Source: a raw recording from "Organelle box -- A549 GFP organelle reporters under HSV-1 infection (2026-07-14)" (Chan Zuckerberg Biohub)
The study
Live A549 human lung adenocarcinoma cells, each well carrying one GFP-tagged organelle marker, were left uninfected or given mCherry-tagged herpes simplex virus 1 (HSV-1) at MOI 3 and imaged on a spinning-disk confocal every 3 hours.

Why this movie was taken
It is one of 32 infected fields (wells C6, D6) filmed with this marker, alongside 17 uninfected fields (A6, B6); nobody chose it for what it shows. Four panels show one field: top left, GFP-tagged ATP1B3 (plasma membrane marker), maximum projection that may not span the full cell depth; top right, label-free phase, one plane; bottom left, the virus's mCherry, which fills infected cells, one plane; bottom right, Hoechst (DNA), one plane. Six frames, at 0, 3, 6, 9, 12 and 15 h after virus was added; 0.351 µm per pixel. Fluorescence is shown at fixed contrast with gamma 0.7, and the brightest parts can saturate. Bleaching, drift and focus are not corrected. Cells can move, divide or detach unseen between frames.

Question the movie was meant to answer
After HSV-1 is added, do the ATP1B3 signal, cell shape, nuclear DNA stain and viral mCherry change over 15 h, and if so when and in which cells?

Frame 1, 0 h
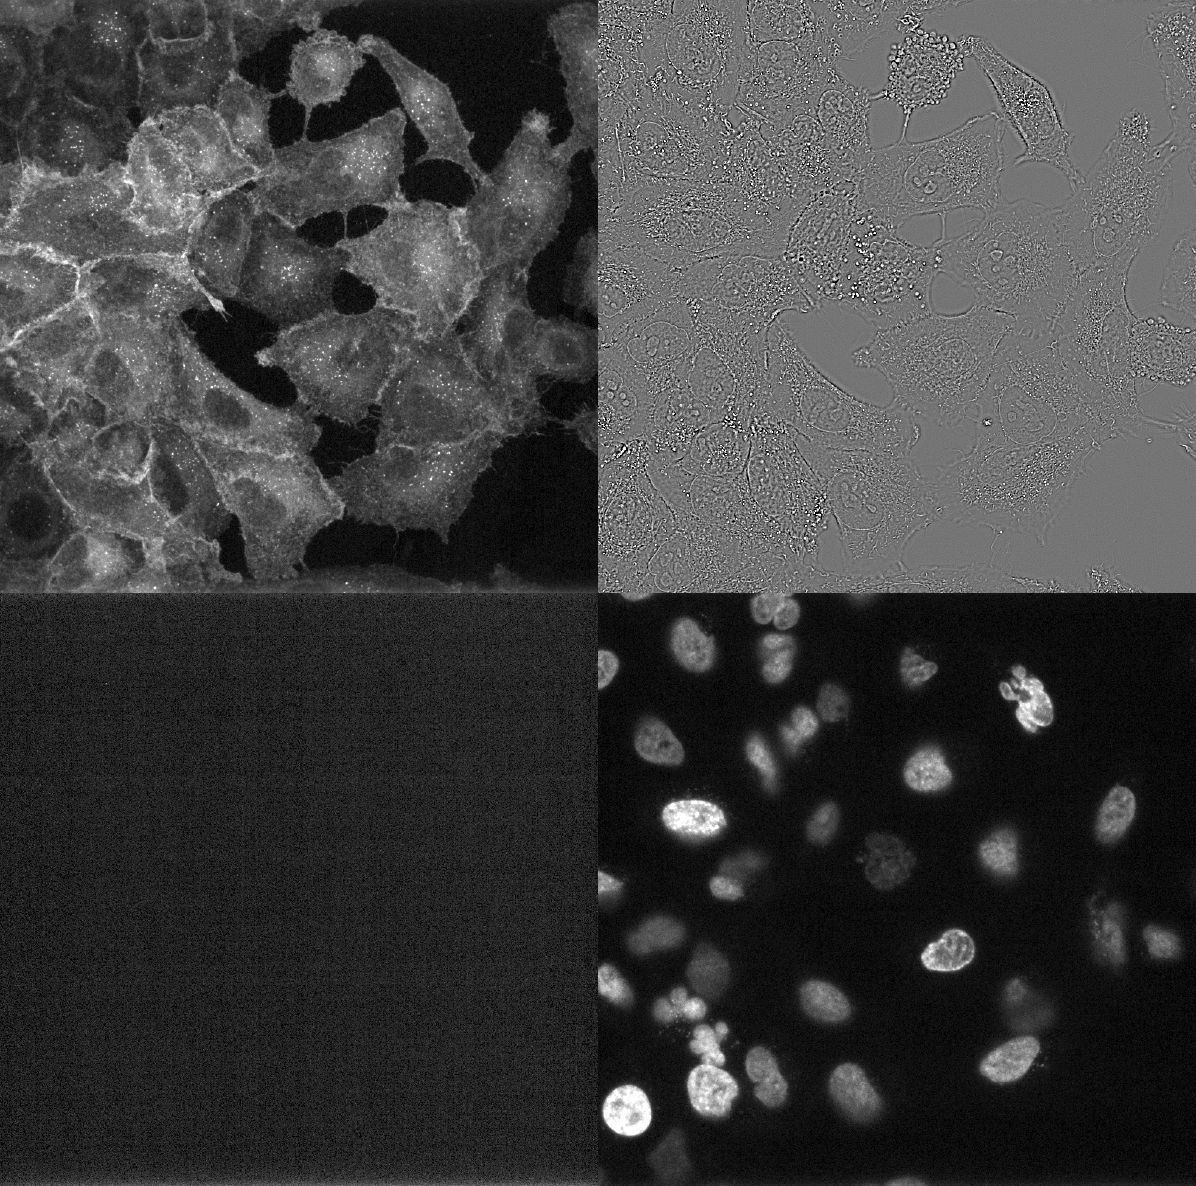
These A549 lung carcinoma cells form an incomplete epithelial sheet, flattened and touching along much of their borders, with open gaps and thin processes at free edges. ATP1B3 is the β3 subunit of the Na⁺/K⁺-ATPase. The β subunit helps the catalytic α subunit fold, leave the ER and reach the plasma membrane, where the pump maintains the sodium and potassium gradients. ATP1B3-GFP accordingly covers the cell surfaces and is strongest at many cell-cell contacts and ruffled edges, where membranes overlap or stand upright in projection. The scattered internal puncta are probably endosomes, lysosomes or secretory carriers.

HSV-1 delivers its genome to the nucleus, where, from other work, it builds replication compartments, displaces host chromatin and suppresses host protein synthesis; infected cells often round up. The experiment asks when each cell makes viral mCherry, and whether its surface, shape and DNA change with it.

At 0 h no cell shows mCherry above background, so viral expression is not yet detectable; this does not exclude bound or entering virus. Most cells are spread with intact oval nuclei, but a rounded, blebbing cell and several lobed or fragmented nuclei, including one in a spindle-shaped cell, are already present. That abnormality predates detectable infection and must not later be credited to the virus.

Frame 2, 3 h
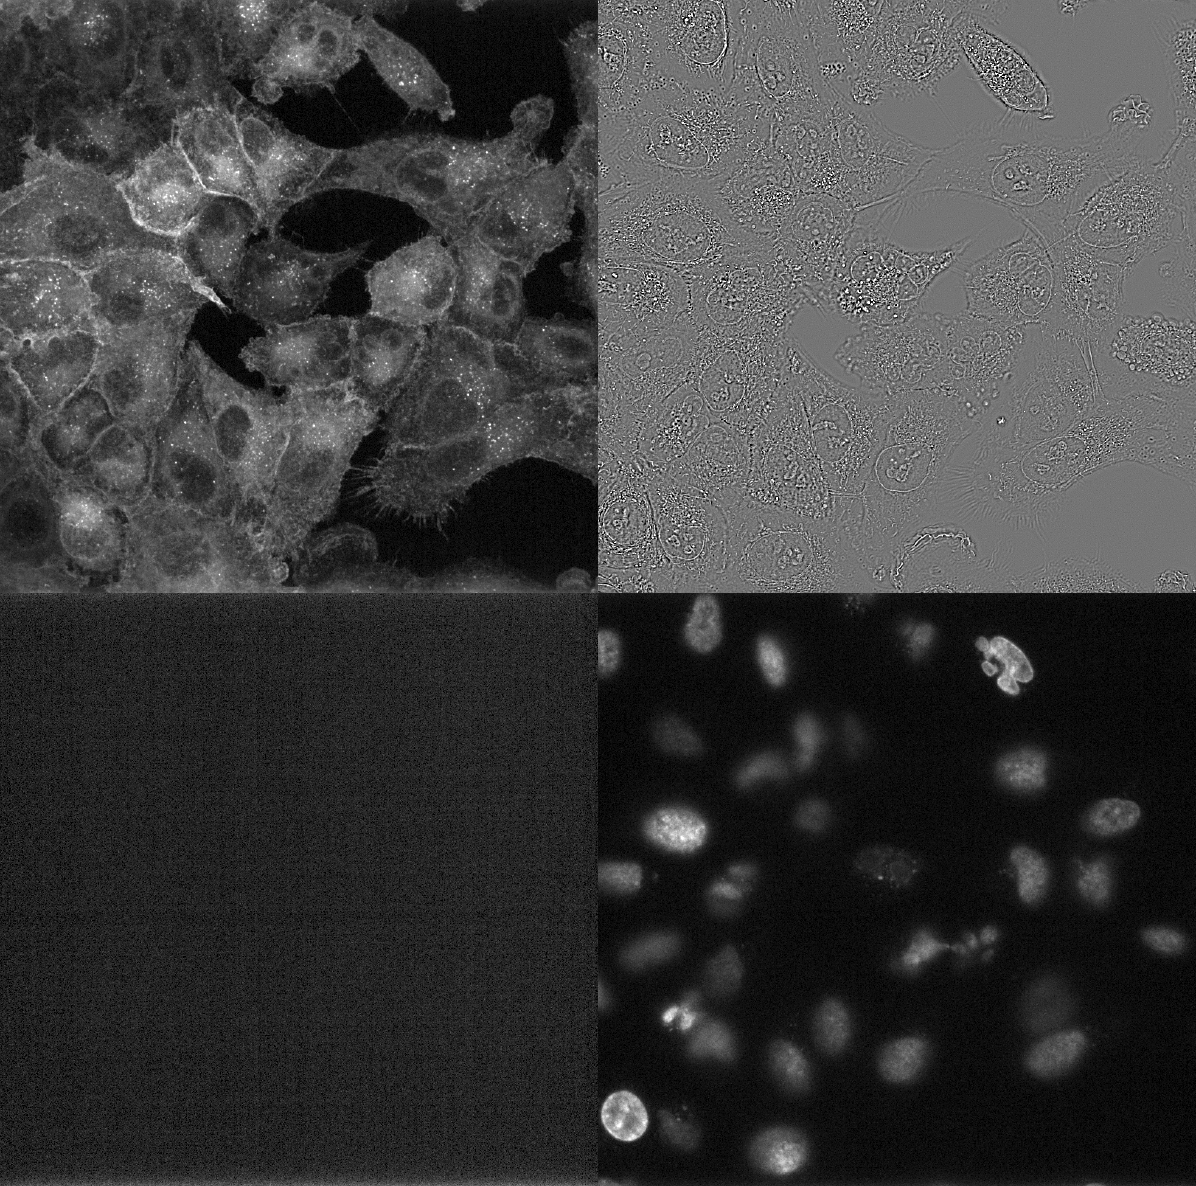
The cells are still remodelling an active sheet, and no cell has detectable viral mCherry. From other work, HSV-1 can express immediate-early genes by 3 h, so the virus may already be working below detection while the reporter accumulates and matures.

Cells shift position, stretch processes across gaps and extend fine fibres at free edges. ATP1B3 still marks surfaces and contacts, with internal puncta, so there is no general loss of the pump subunit from the membrane. The rounded, blebbing cell has probably re-spread with its lobed nucleus, which argues against it having been dying.

Near the centre, where one cell had a bright nucleus with thread-like chromatin, two apposed cells now appear to contain an irregular nucleus joined by a thin DNA strand to small fragments. That cell probably divided unseen and missegregated its chromosomes, leaving a chromatin bridge and micronuclei. Similar fragmented nuclei existed at 0 h, so this need not be viral. Many nuclei look dimmer and blurred, but defocus could explain that.

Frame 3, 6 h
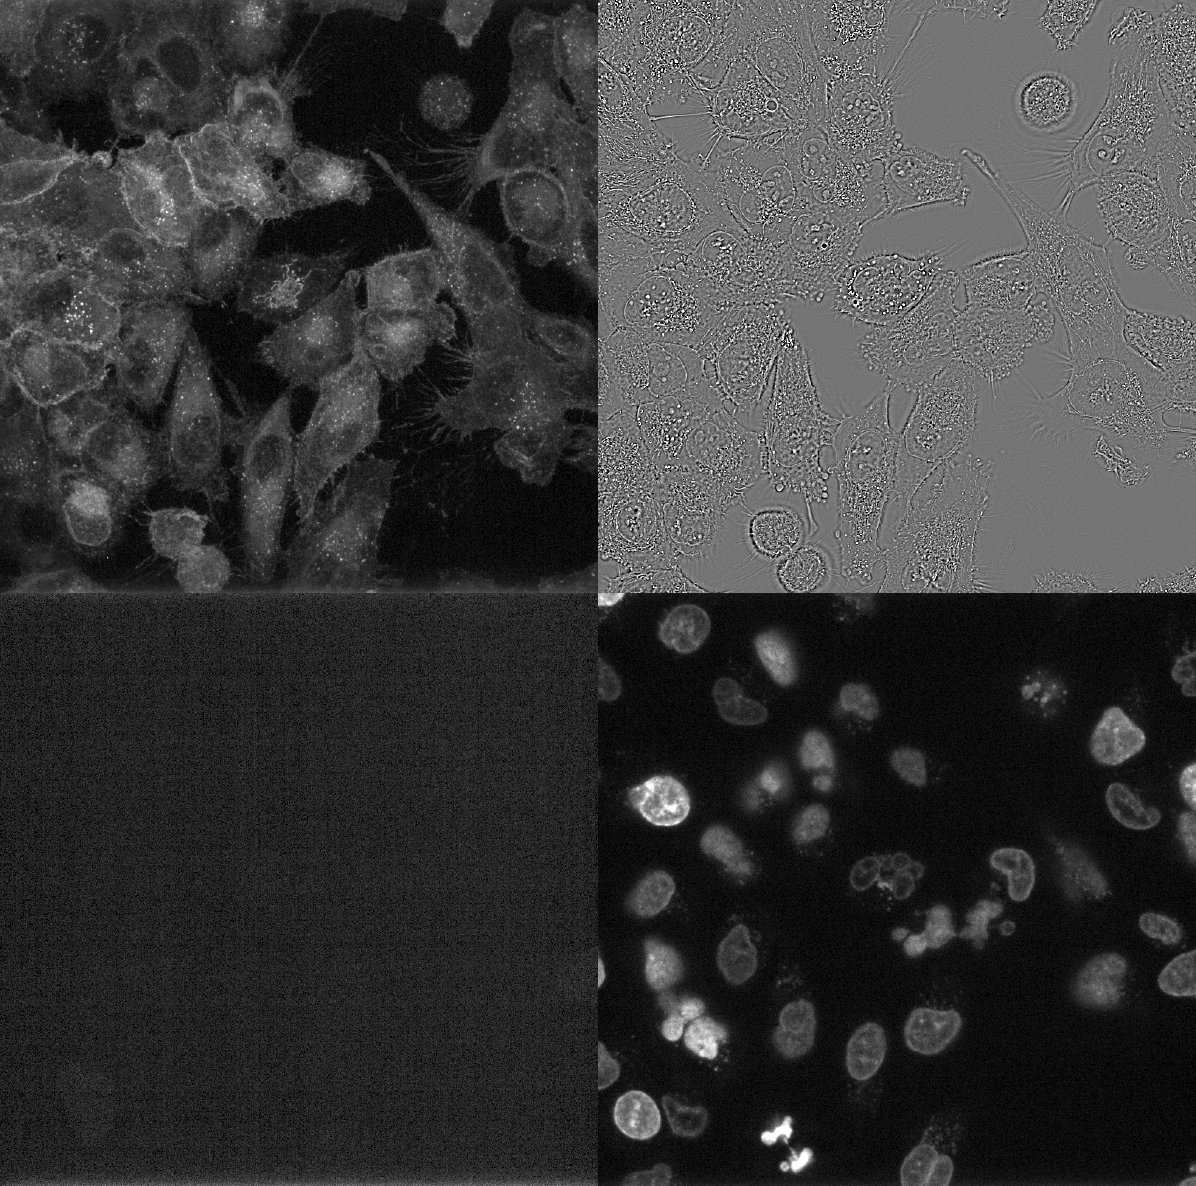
Viral expression is only just reaching detection: one cell at the lower left and one at the right margin show a very faint mCherry haze of similar strength, and the rest remain dark. The sheet is nonetheless loosening. Cells in the centre and lower half have narrowed into spindles and pulled apart, leaving ATP1B3-marked retraction fibres, while contacts on the left persist. Uninfected fields kept or closed their gaps over these hours, which favours early infection below detection, or a response to the inoculum, over ordinary motility. ATP1B3 signal over the cells has fallen to about 60% of its starting level, slightly below the 68-88% of uninfected fields.

Near the lower edge, two apposed round cells hold compact, lumpy chromatin masses, so a cell has reached late anaphase or telophase, probably with imperfect segregation. The earlier central pair keeps its clustered, fragmented nuclei.

In one central cell with a multilobed nucleus, ATP1B3 is now concentrated in a juxtanuclear tubular tangle, probably Golgi or endosomal membrane. Many nuclei show sharper edges, which better focus could explain, but a kidney-shaped central nucleus and one to its right carry a thin DNA rim, possibly the first chromatin displacement.

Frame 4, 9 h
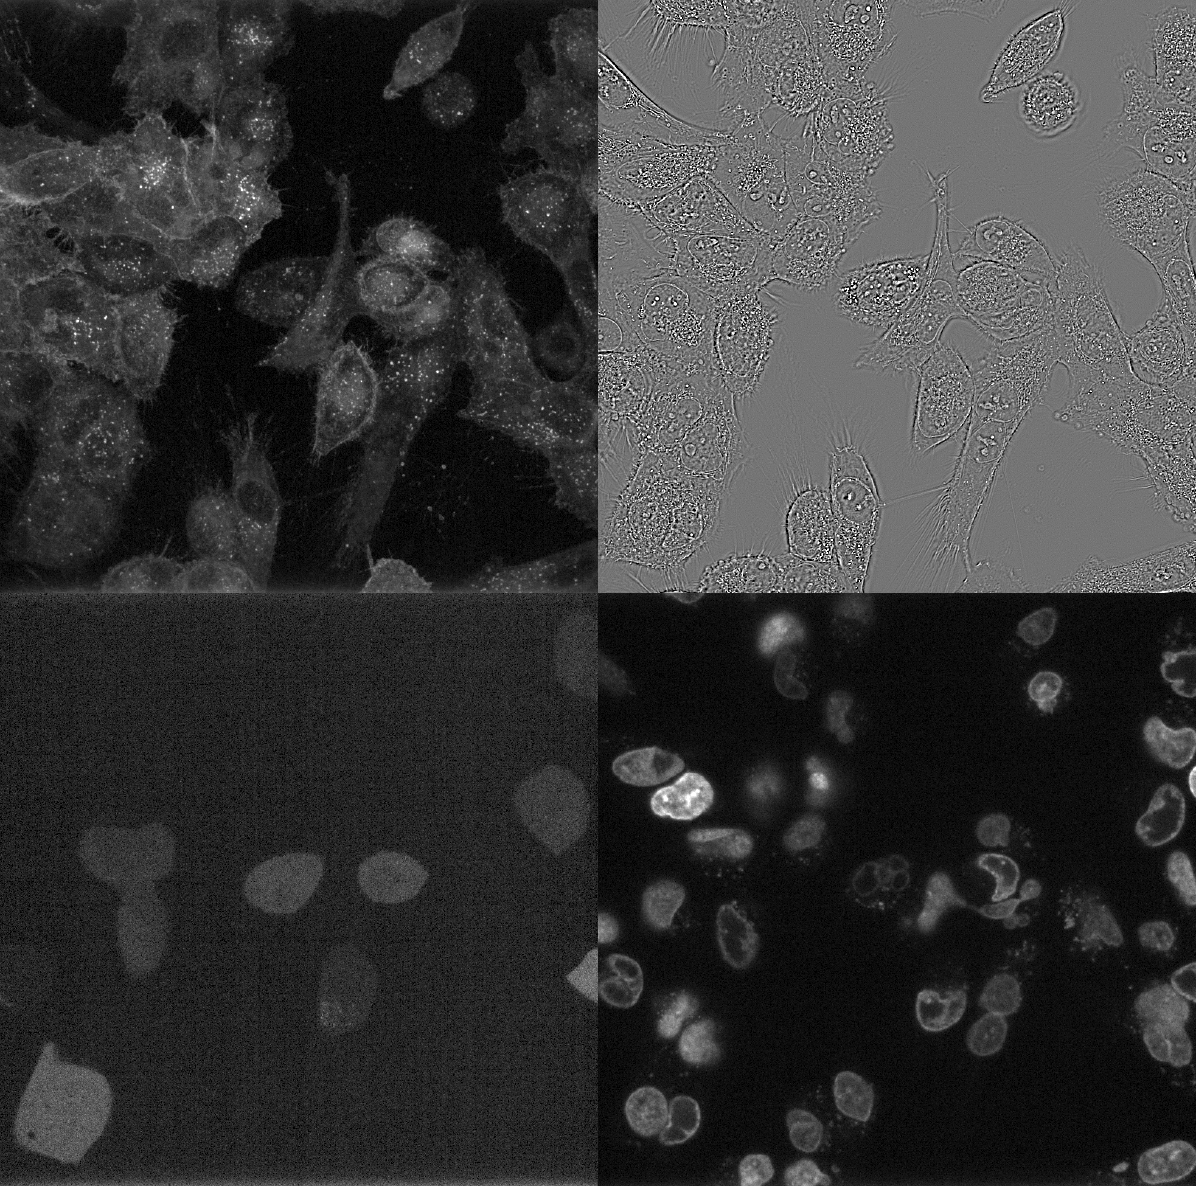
The infection has now become plain, and unevenly so: about nine or ten cells make viral mCherry, brightest in the two that showed a haze at 6 h, at the right margin and lower left, while many neighbours stay dark. Differences in virus dose or in how fast each cell starts viral transcription could explain the spread. The lower-left profile now holds two nuclei at one mCherry level, although at 6 h only one of these neighbours had the haze; fusion would explain this, as would overlap.

Several positive cells have reorganised their nuclei. Hoechst-stained DNA lies as a rim or crescent around a dark interior, most clearly in a central cell whose kidney-shaped nucleus had only a thin rim at 6 h. Nuclei in uninfected fields stay filled, so this fits viral replication compartments pushing host chromatin aside (PMC6832731), though Hoechst does not identify them.

The multilobed cell is now positive and more compact, its ATP1B3 tangle dispersed into sparse puncta. ATP1B3 still covers positive cells but has dropped to about 45% of its starting level, against 67-80% in uninfected fields, in positive and dark cells alike. Puncta stand out more against the fading surface in both groups, unlike in uninfected fields, so some dark cells may already be infected.

Gaps widen around dark cells too. The central missegregated pair, largely dark, still shares a DNA bridge.

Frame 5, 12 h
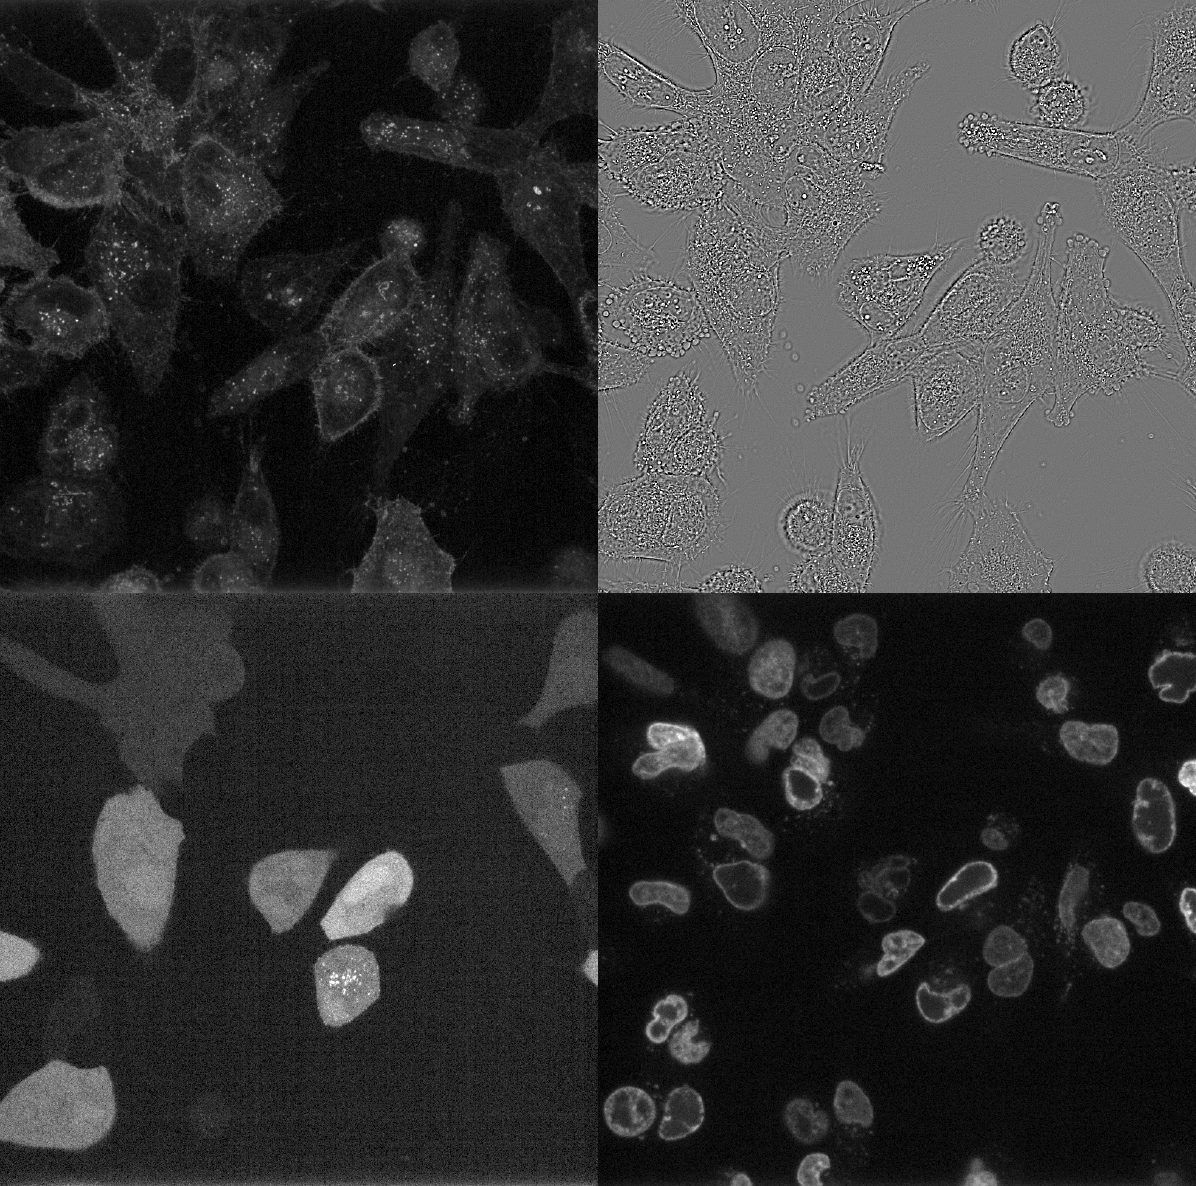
Viral expression is both intensifying and spreading, and some infected cells may be fusing. The central cell with rimmed DNA has brightened about sevenfold and overtaken the lower-left cell, whose mCherry has less than doubled. A large upper-left cluster, dark at 9 h, is now evenly but weakly positive across several nuclei. Below it, two positive cells already joined by a neck at 9 h appear to have become one profile holding two nuclei. Fusion driven by viral glycoproteins would explain both, but overlapping cells or an unseen boundary could too.

Rims around dark interiors now mark about a third of measurable nuclei, including one in that binucleate profile and both lower-left nuclei, strengthening the case for chromatin displacement. The cell below the central one has brightened, and the few mCherry puncta it had at 9 h have become brighter and clustered, perhaps lysosomes or viral assemblies.

ATP1B3 has fallen to roughly a quarter of its starting level in positive and dark cells alike, whereas uninfected fields keep about three quarters, so bleaching alone does not explain it. Loss of the pump subunit through viral shutoff of host synthesis (PMC7925104), or by cell retraction and stress, is plausible. It still outlines positive cells. A dark cell above the central one has rounded up, so rounding does not track mCherry closely.

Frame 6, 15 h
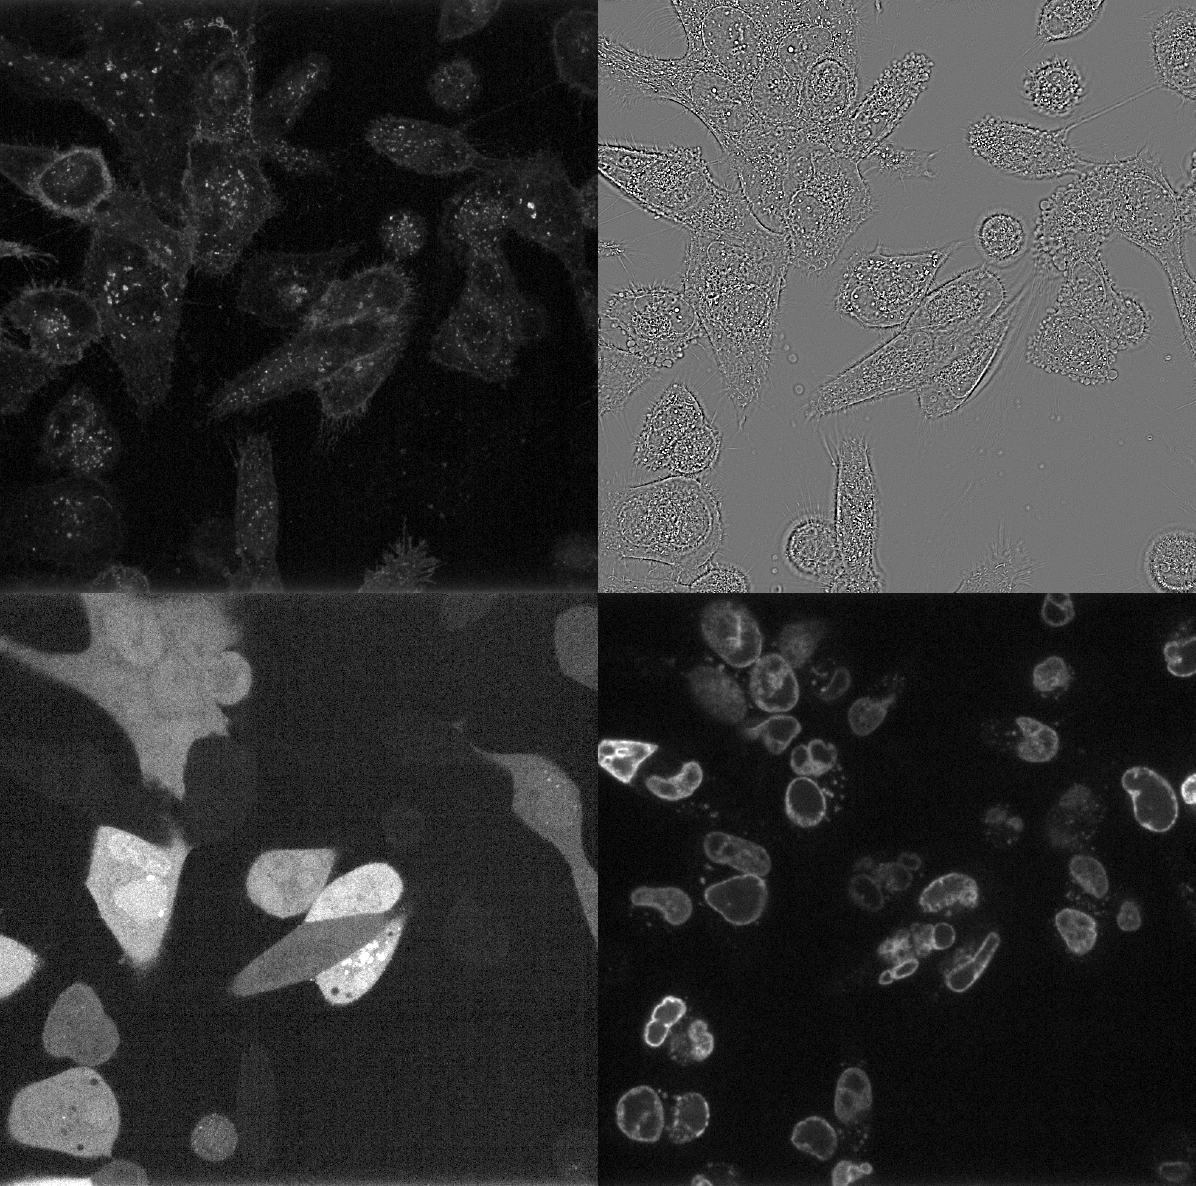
Infection is now advancing both by new cells crossing the detection threshold and by accumulation in those already positive. The spindle cell wedged between the two bright central cells, a lower-left cell and a round cell below them have become clearly mCherry-positive, and several formerly dark cells show a faint haze. One had a rimmed nucleus while still dark at 12 h; since uninfected nuclei do not show such rims, chromatin displacement can precede detectable mCherry here. About half of measurable nuclei are now rimmed.

The upper-left cluster has brightened to one near-uniform level around several nuclei. ATP1B3 marks its border with a faintly positive neighbour but little inside it, strengthening the case for a syncytium. By contrast, the central neighbours differ sharply in brightness across their contacts, so those cells have not mixed contents. The binucleate profile now concentrates mCherry in both nuclei, with bright bodies beside them. The punctate cell has narrowed, with larger puncta and dark vacuole-like spaces.

Retraction continues in weak or dark cells, including one reduced to a spiky remnant. The rounded central cell is now faintly positive, so its earlier rounding may have been viral after all. ATP1B3 still outlines bright cells, but overall it is down to about a fifth of its starting level, against 66-79% in uninfected fields, with dark cells no better preserved than positive ones.

